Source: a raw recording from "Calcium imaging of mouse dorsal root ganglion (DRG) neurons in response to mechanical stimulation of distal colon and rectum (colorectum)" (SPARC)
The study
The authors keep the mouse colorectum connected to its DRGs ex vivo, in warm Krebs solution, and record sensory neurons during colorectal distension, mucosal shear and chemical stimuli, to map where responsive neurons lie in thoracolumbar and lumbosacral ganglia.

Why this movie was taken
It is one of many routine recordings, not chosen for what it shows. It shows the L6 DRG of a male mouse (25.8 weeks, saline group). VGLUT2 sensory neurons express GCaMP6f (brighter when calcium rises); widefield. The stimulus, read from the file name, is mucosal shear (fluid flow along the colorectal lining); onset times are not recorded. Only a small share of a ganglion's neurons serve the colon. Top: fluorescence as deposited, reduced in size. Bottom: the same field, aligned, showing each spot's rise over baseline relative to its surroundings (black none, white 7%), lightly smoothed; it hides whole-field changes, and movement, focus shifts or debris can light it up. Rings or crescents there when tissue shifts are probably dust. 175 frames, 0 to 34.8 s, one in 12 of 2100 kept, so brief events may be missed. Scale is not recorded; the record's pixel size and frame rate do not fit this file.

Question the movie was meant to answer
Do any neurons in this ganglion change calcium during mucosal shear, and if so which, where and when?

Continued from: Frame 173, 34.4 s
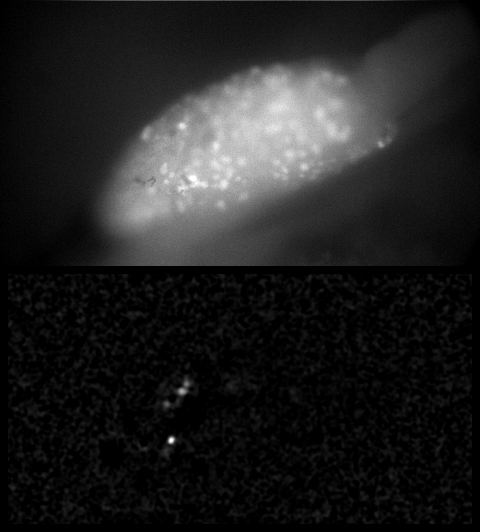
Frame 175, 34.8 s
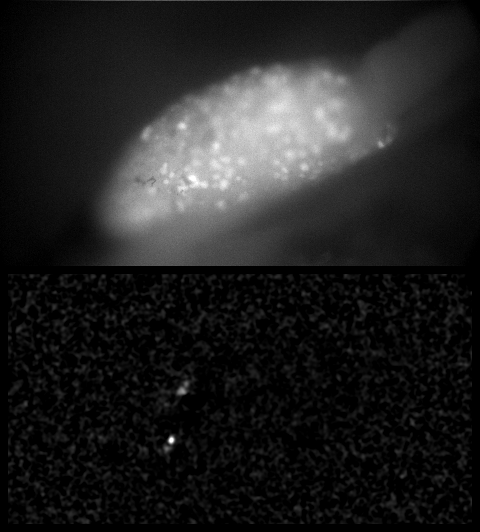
The recording ends with the second compact neuron still at high calcium, over thirteen seconds into its plateau and with no decline in its raw fluorescence. It is therefore probably still firing, and the end of its response is not captured.

The bright soma toward the upper margin holds through 34.6 s and dims only partly by 34.8 s, still about 6% above its earlier raw level. It may carry a calcium rise as well as the effect of movement, but the recording stops before a decay could show which. The third spot nearby, at the position of the persistent cell of the original pair, fades by about half over the last second, as a brief transient would. The patch below the second compact neuron, almost gone at 34.4 s, partly returns at 34.6 s and remains, so the settling is uneven.

The lower-margin neuron stays silent. Across the movie, two nearby cells give the strongest evidence of firing, at staggered times; a few others give small, brief transients, while most of the ganglion shows no clear local response. That sparseness suits a small colonic population, but spontaneous firing cannot be excluded without the shear onset.

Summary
Sensory neurons in this L6 ganglion send spikes from the periphery toward the spinal cord. Spikes that invade the soma admit calcium, which GCaMP6f reports with a slower decay. Most cells showed no clear local response. A cell in the half away from the cord began above baseline, peaked again near 5.2 and 6.8 s, cleared by about 9 s and later gave small brief rises, the clearest at 28.0 s; its weaker neighbour peaked at 1.4 and 24.4 s. The lower-margin neuron gave one transient from about 3 s and had not cleared it when it rose again from 9.2 s. It held high calcium from about 10.4 s, 18 to 22% above rest, eased from about 20 s, fell faster from about 25 s and reached rest only near 32 s. A second compact neuron nearby gave brief rises from about 9 s that grew to a peak near 17.0 s, mostly cleared by 19.0 s, then climbed to a plateau from 21.6 s, about 15% above rest, that lasted to the end. GCaMP6f in DRG somata usually recovers within 1 to 2 s (PMC6513768), so such plateaus probably mean continued firing. One rounded deep cell rose several times between about 8 and 29 s, and two upper-margin spots gave brief, separate transients. Patches that changed together, at about 3, 26.6 and 33.8 s, reflect tissue movement.

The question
Partly. Two neurons change calcium convincingly: the lower-margin cell (5.6 and 14.0 s, fading by 26.6 s, absent at 34.8 s) and the second compact neuron between it and the early disc's position (weak at 14.0 s, strong at 26.6 and 34.8 s). Both are soma-sized, fixed in place, matched in raw fluorescence and out of step, which argues against a shared focus shift. The initially raised cell (0.0 and 5.6 s), its neighbour, the deep cell (9.8 s) and the upper-margin spots are weaker candidates. The movie does not show that shear caused any of this: onset is unknown, and the timing is staggered. Other recordings of this ganglion help a little. In a second shear recording at another focal level, a blurred signal at the lower-margin cell's place also shows a small early rise and then a plateau from about 12 s. In the probable distension recording of the same level, the lower-margin cell rises by up to 20% and the initially raised cell also responds, while the second compact neuron stays flat. Whole-field changes are hidden, and brief events may be missed.

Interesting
1. Both convincing neurons gave brief activity before a sustained plateau, and the second cell's rises grew from one to the next. Their endings or somata may become more excitable with use, or the stimulus may have grown. The sequence is fairly sure, the cause a guess. Repeating timed shear at several flow rates, with and without rest, while recording spikes from the axons would test it.

2. The two cells may belong to different classes. L6 colorectal afferents include mucosal cells (29%), which answer shear but not distension, and muscular-mucosal cells (18%), which answer both (PMC6513768). The second compact neuron's silence in the distension recording suits the first class, and the lower-margin cell's activity in both suits the second. One trial each, without stimulus times, cannot exclude spontaneous bursting. Repeated, timed shear and distension, then cutting the nerve from the colorectum, would separate these.

3. The tissue shifts repeatedly, near 26.6 and 33.8 s, lighting the same places, and the same pattern recurs in the distension recording. Colorectal contractions could tug the ganglion and might also excite endings. Movement is well supported, its source unknown. Filming the colorectum alongside, before and after a smooth-muscle relaxant, would show whether shifts or neuronal firing follow contractions.

